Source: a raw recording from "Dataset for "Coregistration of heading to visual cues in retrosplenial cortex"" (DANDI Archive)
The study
The authors ask how retrosplenial cortex aligns the sense of heading with visual landmarks. Awake mice are head-fixed under a two-photon microscope inside a round, air-floated chamber with visual cues on its wall.

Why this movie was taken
It is one of many recordings, not chosen for what it shows, and may be uneventful. In this set, two sets of wall cues were swapped between recordings; this is the second set (the file name mentions stripes). Female mouse SKKS091 expresses GCaMP6s in excitatory neurons (Slc17a7-Cre); brightening reports calcium rises from firing. One greyscale fluorescence panel, 1.36 µm per pixel, about 650 µm across. The clip covers 0 to 59.6 s in 150 frames, 0.4 s apart, from the first rotation block, lit according to the protocol. Timing assumes 10 raw frames/s as in the paper; the file states about 20. A motor turns wall and floor around the mouse throughout, about 20 degrees/s. Heading relative to the chamber starts at 233 degrees; full turns are completed at 18.0, 35.8 and 53.6 s. Cue positions are not recorded. Four raw frames are averaged per frame, cropped, downsampled and lightly smoothed, with fixed contrast. Sideways motion is corrected; focus shifts and bleaching are not. The picture may be rotated or mirrored.

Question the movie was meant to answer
Does the activity of individual neurons relate to the mouse's heading relative to the wall cues, and if so, how?

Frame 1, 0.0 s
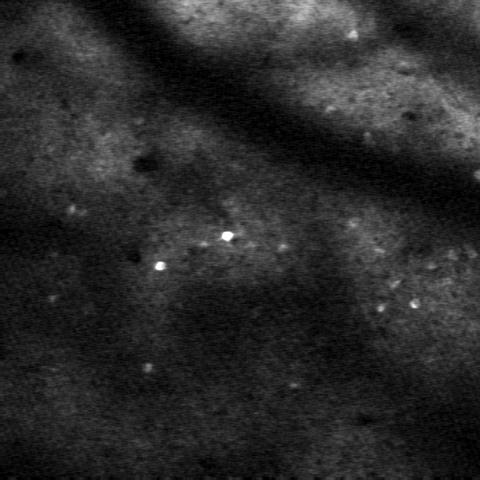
The retrosplenial cortex combines visual landmark input with head-direction and self-motion signals, and its excitatory neurons are imaged here through GCaMP6s, which brightens when spiking lets calcium into the cell. In other work, some retrosplenial neurons fire over a preferred range of headings, and some follow visual landmarks. Because the head is fixed while the wall and floor turn, heading changes relative to the cues without the vestibular signal of a real head turn. A neuron tuned to those cues should therefore brighten at a similar heading on each turn, about every 18 s. GCaMP6s decays over roughly a second or more, so at 20 degrees/s its signal would trail firing by tens of degrees.

At the start, heading 233 degrees, activity looks sparse. Two compact, soma-sized cells near the centre are intensely bright, about a dozen others are fainter, and most neurons blend into a haze of dendrites and axons. The two brightest may be firing strongly, or may simply hold a lot of indicator or resting calcium; one frame cannot separate these. The broad dark bands are probably shadows of overlying blood vessels, which absorb light, so dimness there does not mean silent neurons. Tuning cannot be judged yet.

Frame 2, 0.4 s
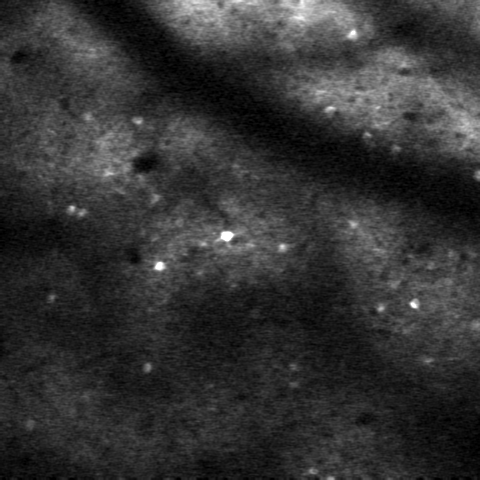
A scattered set of neurons brightens within 0.4 s while the chamber turns only about 8 degrees. Near the dark, vessel-like gap left of centre, one soma-sized cell goes from faint to distinct, two others emerge from the haze, and the weaker member of a close pair farther out gains signal. GCaMP6s can rise this fast after a burst of spikes, so firing is likely for the cells that rise most.

The surrounding neuropil brightens too, by roughly 15–40% almost everywhere, vessel shadows included, while its fine texture keeps the same pattern. That argues for a brief network-wide rise, or for the microscope settling at the very start of the recording, more than for a shift in focal depth, although a small shift cannot be excluded. A true calcium transient in a single cell should outlast this general change or decay on its own over the next seconds. The two brightest cells remain near the display limit, so changes in their firing could be hidden. Nothing yet links any cell to heading.

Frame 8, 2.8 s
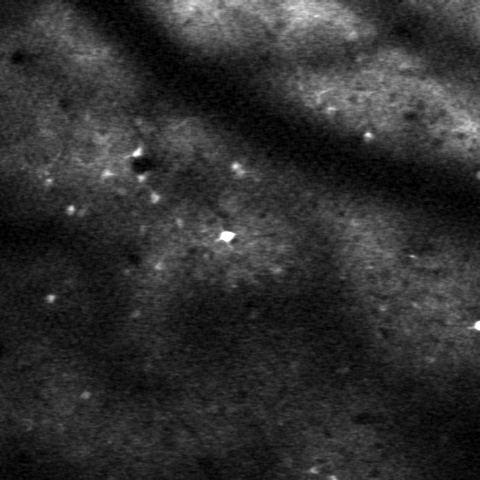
Different excitatory neurons are becoming active and falling quiet in turn as the chamber sweeps through about 48 degrees. The dimmer of the two brightest cells fades gradually into the haze, as do a cell across the field and one beyond the large vessel. Meanwhile a neuron left of the dark gap rises by 0.8 s and then weakens. One hugging the gap, with a short process that is probably a dendrite, lights up around 1.6 s, as does a cell at the field edge, and a close pair nearer the vessel follows from about 2 s.

These staggered rises and second-scale decays fit calcium transients after bursts of spikes, with the fading cells probably having fired before the clip began. Vessel shadows and the gap hold steady, so focal drift is unlikely to explain most of this. The central cell stays near the display limit and remains ambiguous. Such a sequence could reflect different preferred headings, but ongoing activity unrelated to the cues would look the same in a single pass.

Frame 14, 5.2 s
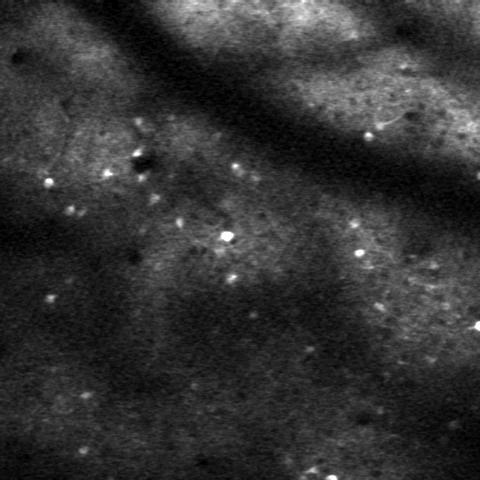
A new group of excitatory neurons takes over as the chamber turns another 48 degrees or so, while some of the earlier ones quieten. The clearest recruit lies between the central cell and the right edge: absent through 3.6 s, it emerges at 4.0 s, is intense by 4.4 s and stays bright, the fast rise and lasting signal expected of GCaMP6s after a strong spike burst. A neuron just below the central cell climbs over the same period, a cell near the left edge is bright by 4.4 s, and a neighbour of the first recruit follows by 5.2 s. Beyond the large vessel, a soma and a thin process, probably its dendrite, appear from about 4.8 s.

Meanwhile the gap-hugging cell and another just below the gap dim. Steady vessel shadows and unchanged cells nearby argue for firing, although slight refocusing could add to the faintest changes; the mesh pattern peaking at 4.8 s is electronic interference. Neighbours rise at different times, but only another turn can test heading tuning.

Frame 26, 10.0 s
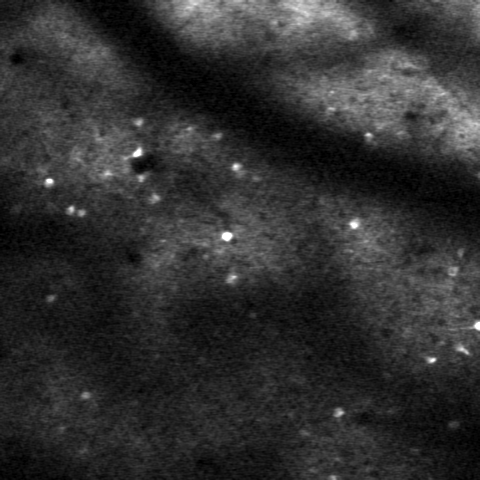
Activity passes between excitatory neurons at different times, most clearly in the cluster between the central cell and the right edge, as the chamber turns another 96 degrees or so. The first recruit there fades through 6.8 s and is nearly gone by 8 s. Its neighbour surges by 6.0 s, with short processes, probably proximal dendrites, and is only slightly dimmer at 10.0 s, longer than one brief burst would usually last, so it probably kept firing. Two cells farther out light up abruptly at 6.0 s, the one nearer the right edge within a single 0.4 s step, and then decline. Another rises from 6.8 s, followed around 7.6 s by one with a short process and one nearer the bottom edge. A cell close beside the central neuron brightens weakly between 6.8 and 8.0 s. A ring-shaped cell appears at 8.4 s, as expected when GCaMP6s is kept out of the nucleus.

Beyond the large vessel, the soma dims and its probable dendrite disappears. The gap-hugging cell has stayed bright since about 1.6 s apart from a shallow dip near 5 s, spanning some 170 degrees, which fits poorly with one narrow preferred heading. Steady vessel shadows favour firing over refocusing. With just over half a turn seen, repeatability remains untested.

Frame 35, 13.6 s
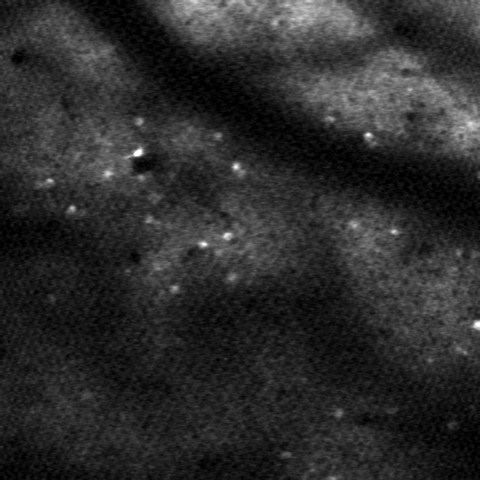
The central neuron is quieting, which clarifies its earlier ambiguity: near the display limit at 10.0 s, though its saturated core is already shrinking, it is visibly fading by 11.2 s and is much dimmer by 13.6 s. Its brightness therefore depended largely on elevated calcium, probably from sustained firing, rather than only on a large store of indicator. Just beside it, the neuron that was weakly active near 7 s emerges around 11.2–12.0 s and peaks near 12.8 s. This opposite change close by makes refocusing an unlikely explanation.

Elsewhere, a neuron left of the gap peaks at about 11.2 s, then declines. A cell below and left of the central pair, and another beyond the earlier right-hand recruits, appear by about 12.0 s. Those recruits fade, as does the left-edge cell, while a soma beyond the large vessel brightens around 12.4 s. The gap-hugging cell stays bright through about 72 degrees of rotation, suggesting prolonged or repeated firing rather than one brief burst. The first turn is still incomplete, so heading tuning remains untested.

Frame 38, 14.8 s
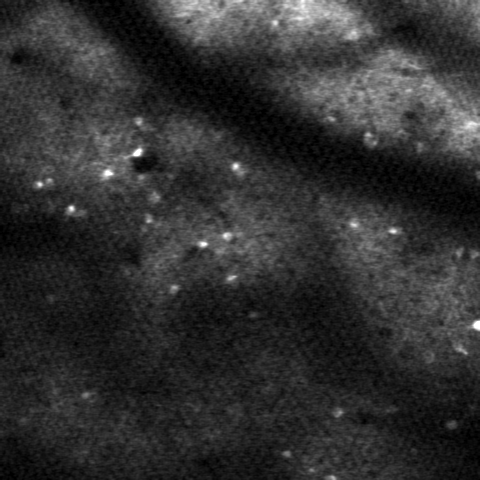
Neighbouring excitatory neurons on the left continue to change activity independently as the chamber turns about 24 degrees. In a close pair near the left edge, one cell emerges at 14.0 s and is the brighter by 14.4 s, while its partner dims. The neuron left of the gap, probably the one that peaked near 11.2 s, climbs again through 14.8 s, and a cell farther below brightens sharply by 14.4 s. These progressive rises fit renewed firing. A second rise so soon would argue against one narrow preferred heading. The gap-hugging cell stays bright.

Beyond the large vessel, the compact soma dims and leaves a ring-shaped profile at 14.8 s, the look of a cell with indicator kept out of its nucleus; it may be the same cell at lower calcium or a second one overlapping it. Another soma there begins to brighten at 14.8 s. The background tissue shows no step in its texture across these frames, so a focal shift is not needed, but the mesh interference at 14.0–14.4 s lifts just before 14.8 s and can by itself make faint cells look sharper.

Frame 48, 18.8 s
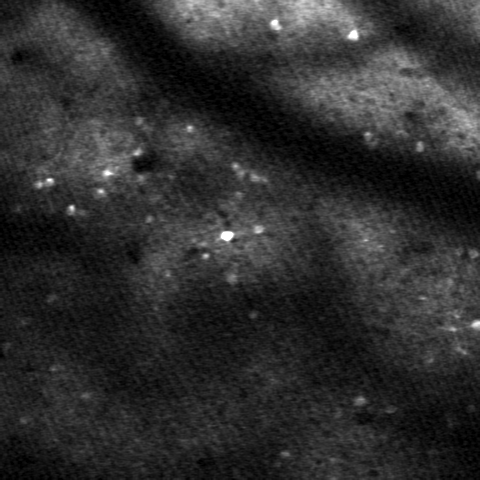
The central excitatory neuron becomes strongly active again, just as the first turn closes. Dim at 14.8 s, it is near the display limit by 15.6 s and still is at 18.8 s, while the close neighbour that was brighter fades, so refocusing is an unlikely cause. It was also near that limit at 0 s, at the same heading as at 18.0 s. That is the first hint of repeatability, but a weak one, because this cell was bright for most of the turn and a chance return is easy.

Beyond the large vessel, one neuron lights up by 15.6 s and a second strengthens by 16.8 s; both remain bright, fitting sustained firing. The gap-hugging cell, with its probable dendrite clearest near 16.0 s, dims from 16.8 s. In the left-edge pair, the partner regains the lead by 16.0 s. A neuron below and left of the gap emerges by 17.6 s, and another toward the vessel around 18.0 s. Second-turn timing will be the real test.

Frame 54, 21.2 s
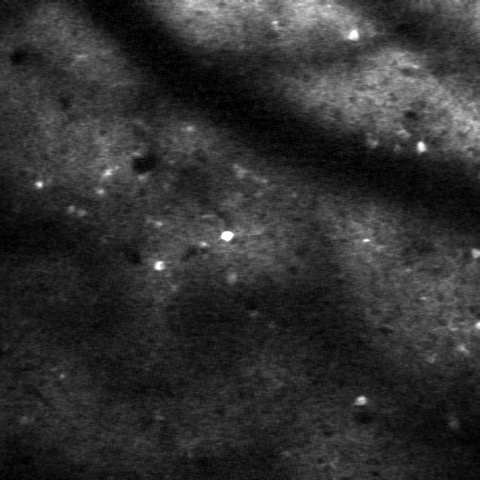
Activity passes to another set of excitatory neurons as the second turn advances about 48 degrees. Beyond the large vessel, one soma climbs progressively from 19.6 s to 21.2 s while the ring-shaped cell beside it weakens, opposite changes that favour firing over refocusing. Below and left of the central neuron, a cell becomes bright by 20.8 s; by position it is the dimmer of the two cells that were intense at 0 s. The central neuron's close neighbour begins to rise with it, and others near the right edge and bottom also strengthen. Of the two neurons previously sustained beyond the vessel, one fades and the other stays intense, as does the central cell.

This interval revisits the headings of about 0.8–3.2 s. The gap-hugging cell, which lit up there on the first turn, now fades away, which weakens the case for reliable tuning in it. The cell below and left was already decaying at these headings on the first turn but rises now, so any match is loose. One repeat cannot settle either case.

On the left, one of the left-edge pair and a cell of the pair below it fade over one to three seconds, while the left-edge partner brightens beside them. That pace fits GCaMP6s decay and the opposite change argues against a focal shift.

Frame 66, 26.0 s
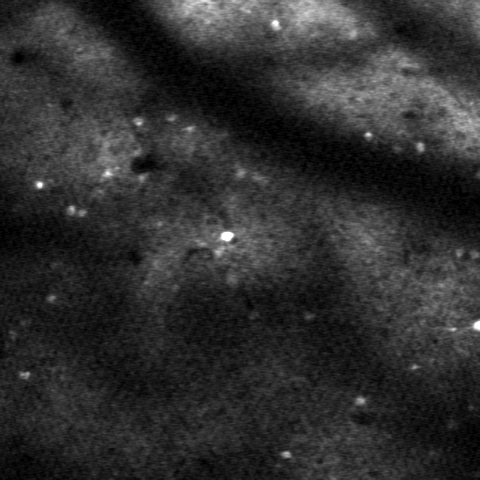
Activity again moves between excitatory neurons as the chamber turns about 96 degrees. The cell below and left of the central neuron decays from 22.0 s and is lost in the haze by about 25 s; the central neuron's close neighbour peaks around 21.6–22.4 s, and a cell just above the first, toward the gap, peaks around 23.4 s before both fade. Two cells between gap and vessel appear by 22.8 s; one peaks near 24.0 s as the other keeps rising. Beyond the vessel, one soma surges by 22.8 s and stays bright while its neighbour dims. A right-edge neuron strengthens with a thin process, probably its dendrite. These opposed, staggered changes favour firing over refocusing.

These headings match about 3.2–8.0 s. Most of the right-hand cluster does not repeat its strong first-turn surge, but one member does: the neuron nearer the right edge that lit up abruptly at 6.0 s rises again from 24.0 s and peaks near 25 s, about half as bright. Its onset comes at nearly the same heading, within about 10 degrees, so it is the first serious candidate for heading or cue tuning; two passes could still agree by chance. The central neuron is again bright, as before; if heading drives it, it should dim from about 29 s.

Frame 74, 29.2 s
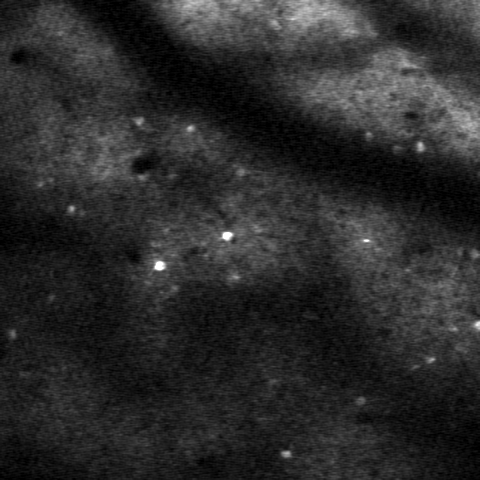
The excitatory neuron below and left of the central one fires strongly again as the chamber turns about 64 degrees. It was bright at the start of the clip and again at about 21–23 s, is lost in the haze through 27.6 s, emerges at 28.0 s and is intense by 28.4–28.8 s, as a dense spike burst would produce. It was silent at these headings on the first turn. A narrow spot in the right-hand tissue brightens alongside it; smaller than most somata here, it is probably a dendrite or the edge of a cell body.

Meanwhile left-side neurons quieten in turn: the left-edge cell by 27.2 s, the one left of the gap by 28.0 s and the close pair by 29.2 s. This staggering fits separate calcium decays. Beyond the vessel, one soma weakens while its neighbour strengthens.

The central neuron remains near the display limit, though the saturated part of its soma has shrunk since about 26 s. Its first-turn fade began at this heading, so the next few seconds are the real test.

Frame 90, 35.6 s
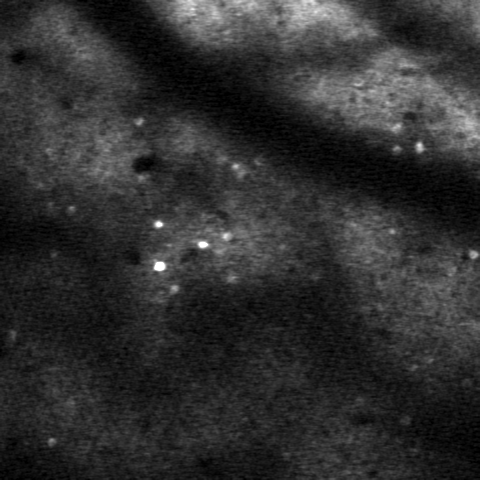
The central neuron repeats half of its first-turn pattern. Near the display limit at 29.2 s, it weakens by 31.2 s and is faint by 32.4 s, matching its first-turn fade from 11.2 to 13.6 s, so a heading-linked decline is possible. But it should then have been intense again from about 33.5 s; it stays dim, recovering only slightly by 35.6 s. Heading alone therefore does not set its activity, although weak or variable tuning remains possible.

Its close neighbour emerges by 31.2 s, is intense by 32.4 s and stays so, arguing against refocusing. That neuron was also active near 22 s, at a quite different heading of the same turn. The strongly firing cell below and left has remained bright for about seven seconds, some 135 degrees, implying sustained or repeated firing, and the neuron above it, which peaked near 23.4 s, strengthens from 32.4 s. Meanwhile the narrow right-hand spot, a right-edge cell and a cell near the bottom fade away. Several faint cells appear by 35.6 s as the whole field brightens by roughly a tenth without a change in background texture, which fits a brief rise in network activity better than refocusing.

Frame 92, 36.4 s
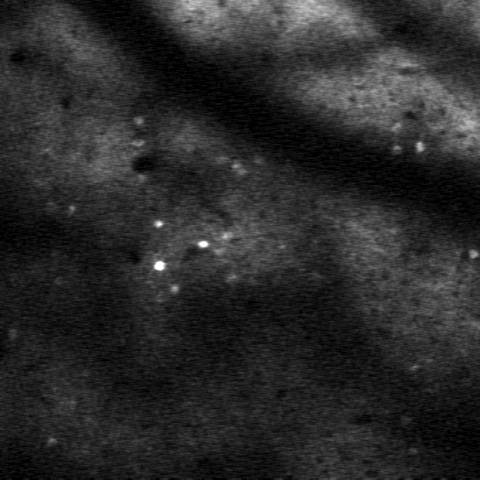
The central neuron is not active at the starting heading this time. It was near the display limit at 0 s and 18.0 s, but as the second turn closes at 35.8 s it is dim, and it is still dim at 36.4 s. This undercuts the earlier hint of repeatability: a fixed, reliable response to heading cannot explain its activity, though weak or state-dependent tuning remains possible. Its close neighbour and the cell below and left stay intense, probably through continued firing.

Next to the dark gap, on the side toward the large vessel, a flattened patch emerges at 36.0 s and strengthens by 36.4 s. It lies about 12 µm farther from the gap than the gap-hugging neuron, whose own place stays dark, so it is probably a different cell or process becoming active.

A small spot in the right-hand tissue disappears and several other cells dim as the neuropil weakens for about one frame. The background texture does not change, so a brief dip in network activity or in the microscope's signal is likelier than a focal shift.

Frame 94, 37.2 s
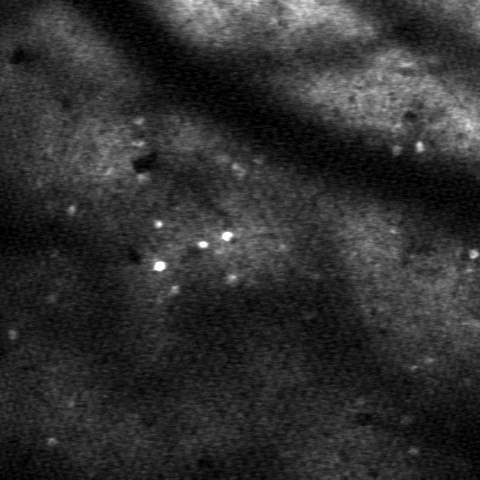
The central neuron fires strongly again, probably in a dense spike burst. Faint at 36.4 s, it is near the display limit by 36.8 s and stays there at 37.2 s, while its close neighbour remains bright, which argues against refocusing. It returns about one second, or 20 degrees, after the second turn closes. This renewed rise is roughly 70 degrees later in the turn than on the first pass, when it was intense again by 15.6 s. The pattern so far is a long active phase with one quiet phase per turn, whose end varies more than its start. That could be broad, variable heading tuning, but slow firing changes unrelated to the cues would look the same.

A cell just below it strengthens more gradually. The separate patch beside the gap brightens further at 36.8 s and persists at 37.2 s, as expected of a calcium rise in a distinct cell or process; the gap-hugging neuron itself stays dark. The field recovers from its brief dimming at 36.4 s, which may account for smaller changes such as the brightening just below the gap.

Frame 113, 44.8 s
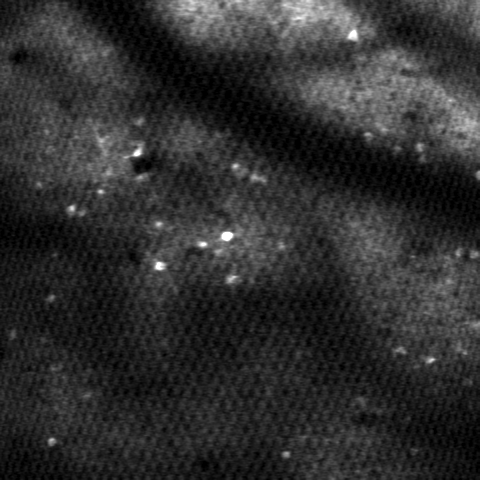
The central neuron stays near the display limit as the chamber turns about 150 degrees, as it was over these headings on both earlier turns. This third match leaves a broad, variable heading-linked active phase possible, though slow firing unrelated to the cues remains an alternative. The next test is whether it fades from about 47–49 s.

A more precise repeat comes from the neuron near the right edge that lit up at 6.0 and 24.0 s. Dark until 41.2 s, it emerges at 41.6 s and is bright by 42.4 s, its third onset at nearly the same heading, within about 10 degrees. A bright neighbour about 20 µm away keeps its own time course, so focus is unlikely to produce it.

The cell below and left stays intense until about 44 s, then dims by 44.8 s, after about 15 s, or 300 degrees, of probably sustained firing. At these headings on the second turn it fired only at about 21–23 s and was then quiet, so heading alone cannot explain it.

A neuron below and left of the gap emerges by 40.8 s and strengthens through 43.6 s. The gap-hugging cell lights up at 44.4–44.8 s with its probable dendrite; it was active at this heading on the first turn but not the second. A left-side cell and one beyond the large vessel return at the same moment, suggesting co-activation; mesh interference starting then makes a small focal contribution hard to rule out.

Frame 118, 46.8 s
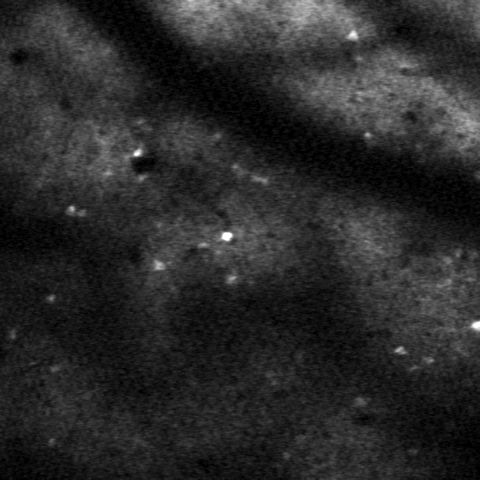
Excitatory neurons near the centre quieten one after another while a different group becomes active, as the chamber turns about 40 degrees. The strongly firing cell below and left decays progressively, as expected of GCaMP6s once firing slows. At almost this heading it was silent on the first turn and began its intense phase on the second (28.0 s), so three passes give three different behaviours, which argues against simple heading drive. The central neuron's close neighbour also fades, mostly between 44.8 and 46.0 s.

In the right-hand tissue, a cell at the field edge emerges by 45.6 s and is intense from 46.0 s, probably after a spike burst. Farther in, one neuron strengthens from 45.2 s as its neighbour dims. The right-edge neuron that returned at 41.6 s fades by 46.8 s, having outlasted its second-turn response. These opposed changes favour firing.

The gap-hugging cell stays bright, with its probable dendrite weaker but still faintly present. The central neuron remains near the display limit; its predicted decline is still untested.

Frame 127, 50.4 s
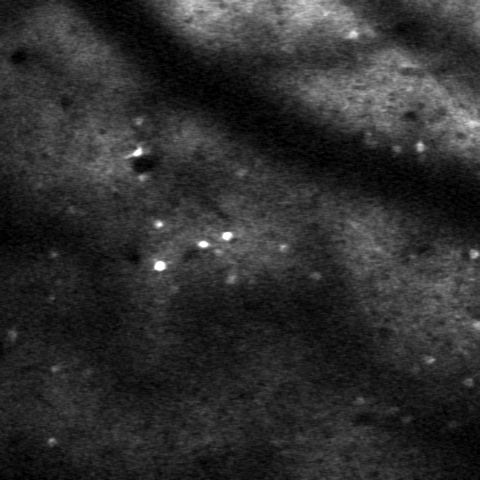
A group of central excitatory neurons becomes active again, at headings that only partly match their earlier firing. The central neuron's close neighbour rises from about 48.0 s and is intense by 48.8 s, roughly 12–13 s into the turn; it had onsets about 11–12 s and 13 s into the earlier two. But it also fired near 22 s, about 4 s into the second turn, so this heading is not the only one that accompanies its activity. The cell below and left, fading at 46.8 s, is near the display limit again by 48.0–48.4 s, about 40 degrees later than its strong second-turn onset; it too fired at about 21–23 s, and it was silent here on the first turn. A neuron above it, toward the gap, joins by 48.8 s, earlier than its second-turn plateau and unlike its separate peak near 23.4 s. These cells rose together on the second turn as well, so shared network drive is as good an explanation as heading.

The central neuron fails its test: it stays intense through 50.4 s, when it should be faint.

The gap-hugging cell and its probable dendrite brighten together from about 49.2 s, while the left pair and right-edge cell fade. The field is at its dimmest around 48.4–48.8 s, but its texture is unchanged, so refocusing is unlikely to explain these rises.

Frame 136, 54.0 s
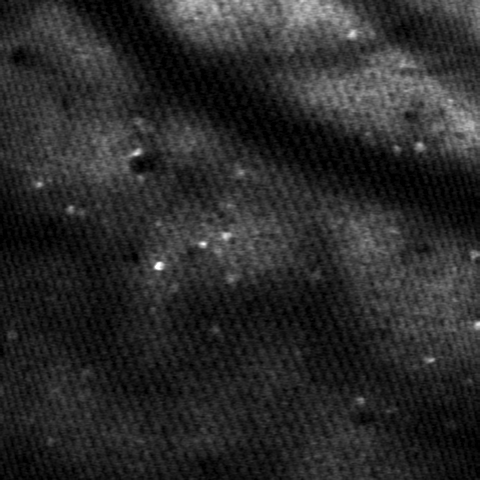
The excitatory neurons that fired together near the centre now quieten at different rates as the chamber turns about 72 degrees and closes its third turn. The cell toward the gap fades first, from 51.2 s, and is almost lost by 52.8 s. The central neuron's close neighbour weakens from about 52.0–52.8 s, as calcium would after firing slows. The cell below and left stays bright across these headings, as it did on turn two.

The central neuron remains intense through most of turn three and clearly weakens only at 54.0 s. My suggestion of one quiet phase per turn with a fairly fixed start therefore looks wrong, and slow firing unrelated to the cues gains weight.

On the left, a cell near the edge and one of a close pair emerge by 51.2 s; the pair's partner shows by 52.8 s. A soma beyond the large vessel peaks around 52.0–52.8 s, then dims, like a calcium transient. The gap-hugging cell also dims at 54.0 s; mesh interference and perhaps slight refocusing limit what fainter cells can tell us.

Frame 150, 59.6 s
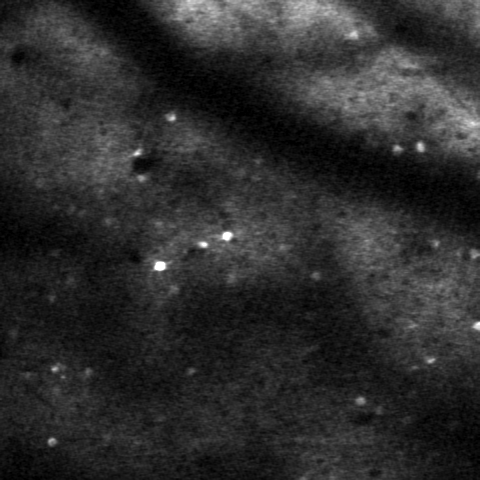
The central neuron falls silent and then fires strongly again as the chamber turns about 112 degrees. It fades by 56.0 s, is lost in the haze through 57.6 s, rises at 58.4 s and is near the display limit by 58.8 s, probably after a dense spike burst. Its neighbours stay bright, so refocusing is unlikely. It was intense at these headings on all three earlier turns, so my suggested heading-linked active phase now looks wrong. Its recoveries (about 15.6, 36.8 and 58.4 s) come roughly 21 s apart, longer than one turn, and so drift later in heading. Slow firing changes not locked to the cues fit better, though three recoveries are few.

Between gap and vessel, a soma emerges from about 55.6 s and stays bright, while left-side cells fade by 58.8 s. A ring-shaped cell near the bottom and the pair beyond the vessel strengthen.

Overall, the brightest central cells do not follow heading reliably. The right-edge neuron that switched on at 6.0, 24.0 and 41.6 s is the exception, with three onsets within about 10 degrees of one another. Confirming it as tuned would need many more turns and recorded cue positions.

